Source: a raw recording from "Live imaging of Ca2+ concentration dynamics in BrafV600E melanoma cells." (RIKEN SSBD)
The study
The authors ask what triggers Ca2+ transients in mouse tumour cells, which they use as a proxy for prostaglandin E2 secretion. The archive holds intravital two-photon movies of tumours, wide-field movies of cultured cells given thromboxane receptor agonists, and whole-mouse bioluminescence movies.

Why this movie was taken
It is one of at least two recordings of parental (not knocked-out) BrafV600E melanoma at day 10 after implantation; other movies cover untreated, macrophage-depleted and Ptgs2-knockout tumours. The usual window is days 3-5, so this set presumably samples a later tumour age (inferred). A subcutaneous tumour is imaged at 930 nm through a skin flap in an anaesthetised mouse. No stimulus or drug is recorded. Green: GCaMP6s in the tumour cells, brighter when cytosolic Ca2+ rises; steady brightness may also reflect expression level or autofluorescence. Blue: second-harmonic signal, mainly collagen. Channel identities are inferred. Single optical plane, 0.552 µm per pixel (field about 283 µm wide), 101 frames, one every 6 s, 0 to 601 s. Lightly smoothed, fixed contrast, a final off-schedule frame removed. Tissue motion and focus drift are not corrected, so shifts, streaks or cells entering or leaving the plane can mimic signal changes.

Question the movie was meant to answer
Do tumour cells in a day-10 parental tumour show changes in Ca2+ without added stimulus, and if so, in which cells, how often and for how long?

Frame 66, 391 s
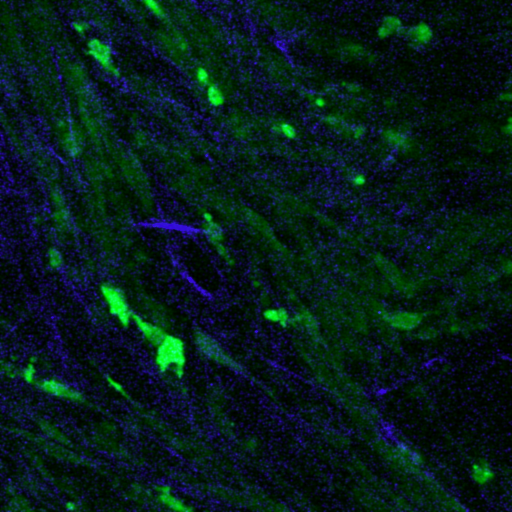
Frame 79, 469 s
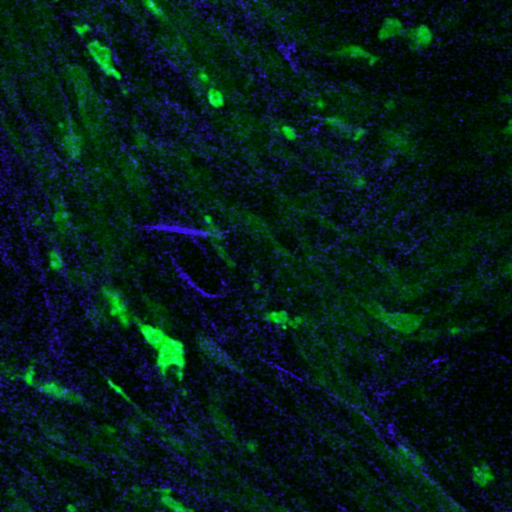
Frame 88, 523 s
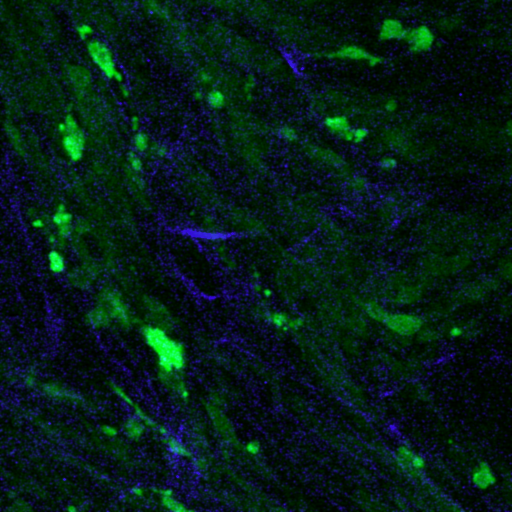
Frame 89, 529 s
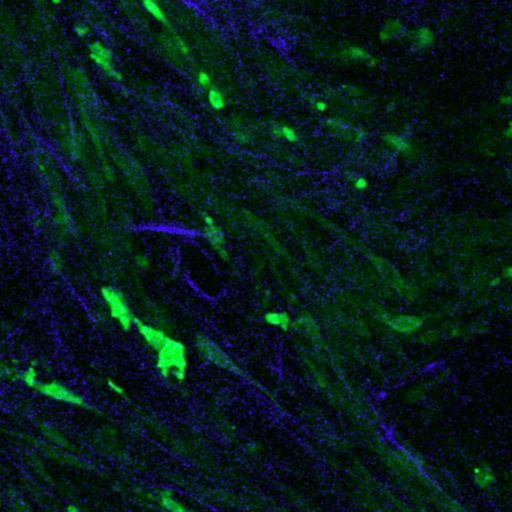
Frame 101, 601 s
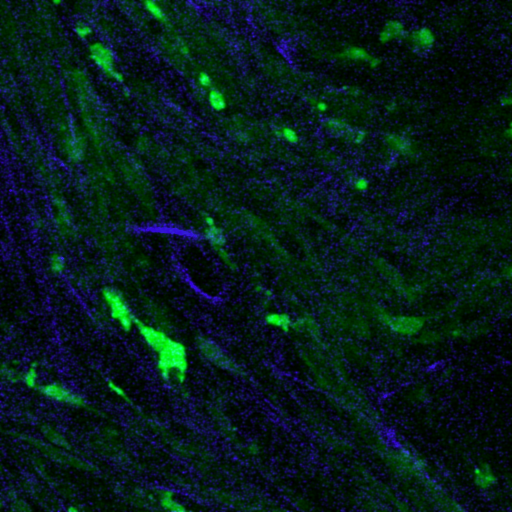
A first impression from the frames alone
A signal front fills the dark gap between two ragged cells and never decays. Seen: the gap is dark in every depth sampled through about 343 s. A dim glow leaves the stub by about 361 s, a wedge spans the gap by 391 s, and a broad arm continuous with the lower cell forms by about 430 s. The arm is still there after the 529 s snap-back and at 601 s, so resectioning cannot create it. The front is slow (roughly 0.3 µm/s from the earlier notes), the region behind it keeps brightening, and there is no recovery. Established: ordinary Ca2+ waves in cells usually travel at several µm/s or more and decline, so this is unusually slow and lasting. Inference, in order of preference: (a) irreversible Ca2+ loading creeping along a dim, already present third cell or process whose bright end is the stub; (b) indicator-filled cytoplasm pushed through a narrow neck into a protrusion; (c) a debris-laden autofluorescent phagocyte bridging the pair; (d) material transfer between two cells. A fixed outline that brightens would favour (a); an outline that advances would favour (b) or (c).

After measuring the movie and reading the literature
One tumour cell lights up and stays lit
In one movie of a living mouse tumour, a dim patch that looks like a single cell squeezed between two very bright ones lit up within about a minute and a half, starting at its thin tip, and was still bright when the recording ended three to four minutes later, as a cell flooded with calcium might.

What cannot be tested comes first. This is one event in one of six movies, without a red reference, death dye, z-stack or later frames. Calcium, death, cell identity and irreversibility are inferences.

The event itself is real. Two very bright, ragged cells sit about 15 µm apart, and the gap between them is dark for nearly six minutes. It averages 8-12 units through frame 57 and 175-205 after frame 70, while nearby tissue stays at 11-13. Focus drifts and jumps, so I matched depths using everything outside the event. All 13 frames from 89 on are far brighter in the gap than their best early match. The match is not perfect: r is about 0.9 and a reference cell is dimmer. The file is single-plane, not a projection, and the frames are not averaged or repeated; smoothing and clipping blur and cap values but cannot create the change.

What fills the gap keeps its outline. Width stays near 6.6 and 8.3 µm at two positions while it brightens. Inside is a dim, round, nucleus-like zone about 8 µm long in a steady place. It lags the cytoplasm, at 0.31 of its brightness in frame 60 and 0.87 in frame 75, but its rim is incomplete. I read this as a third cell that was there all along, the bright stub being its tip. Against this, the pocket was no brighter than its surroundings beforehand.

Light begins at the stub and reaches the far end, 10 µm away, 20-30 s later. Apparent speed is 0.29-0.64 µm/s depending on threshold: graded filling rather than a sharp wave. A calcium leak at one end would do this; so would slow entry of indicator through a neck. The stub does lose signal in 13 of 13 matched pairs, which favours transfer. Yet stub and upper body together lose at most about a third of what the arm gains, and the lower cell gains. Saturation and unseen depth keep transfer possible.

Brightness holds for about 200 s, to the end. 'Never decays' is too strong, though this is long beside the 30-s median of T-cell-induced calcium events in GCaMP6s melanoma. Lasting signal with a filled nucleus is described in injured neurons. I favour a sustained calcium rise, with injury about even odds.

No comparable event was found in five other movies, two of them too coarse in time. The likely source paper could not be read. Its worth is a clear single example of a known kind.

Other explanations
(d) Indicator transfer or fusion from a bright neighbour, 11%. For: tip-first graded filling through a neck; stub loses 1,400-4,500 units in 13 of 13 matched pairs; upper body falls in 8 of 13. Against: combined in-plane loss is at most about a third of the arm's gain, and the arm ends brighter (about 220-250) than the stub (about 90-130). Weakened by saturation and unseen out-of-plane volume.
(b) Cytoplasm pushed into a growing protrusion, 7%. For: continuous neck, slow creep of the stub tip beforehand. Against: constant width, steady nucleus-like zone.
(c) Phagocyte with autofluorescent debris, 3%. Against: fixed outline, smooth filling. Blue in the arm rises 15 to 42; green bleed-through would do this, but a spectrum was not available.
Focus drift, sliding or a cell rising from an unsampled plane, 4%. Against: depth-matched pairs and a stationary flanking process; the match is imperfect (r about 0.9, reference spindle cell 31% dimmer).
Ordinary long transient that would recover after the file: 20-25% within the favoured class. Laser damage as trigger: untestable.

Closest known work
Nearest opened: PMC8410835 (passages read). GCaMP6s B16F10 melanoma; perforin-dependent Ca2+ influx starting at the T-cell contact, also imaged in vivo; median 30 s, 90% of cells surviving. Same: locally started Ca2+ rise in one melanoma cell. Left as new here: one case with no visible trigger, a tip-first fill taking tens of seconds, and no recovery in about 200 s.
PMC11232372 (passages read): 'GCaMP-filled' Ca2+-loaded injured neurons, related to propidium iodide and calpain, GCaMP entering the nucleus. Same: lasting high signal, filled nucleus. Differs: neurons in slices; the passages read do not describe a sweep.
PMC4359305 (Methods passages only): intravital tumour Ca2+ and death after phototherapy. Differs: induced.
PMC7681101 (abstract only): intravital Ca2+ and caspase-3 sensors in tumour cells killed by T cells.
PMC10945702 (passages): says Ca2+ transients were frequent in melanoma tissue.

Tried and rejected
First kymograph axis missed the arm, redone in a check. Refocusing rejected as sole cause by 13 of 13 depth-matched late frames. An advancing protrusion judged unlikely from constant width. Automatic disc fitting failed after the event because it locked onto the cell edge; an interior-minimum search found a minimum in only 2 of 12 time groups. Candidate repeats in N2, Figure4D N1 and clodronate inspected and rejected. A check returned nothing and was rerun as a check. A single front speed rejected: it depends on threshold.

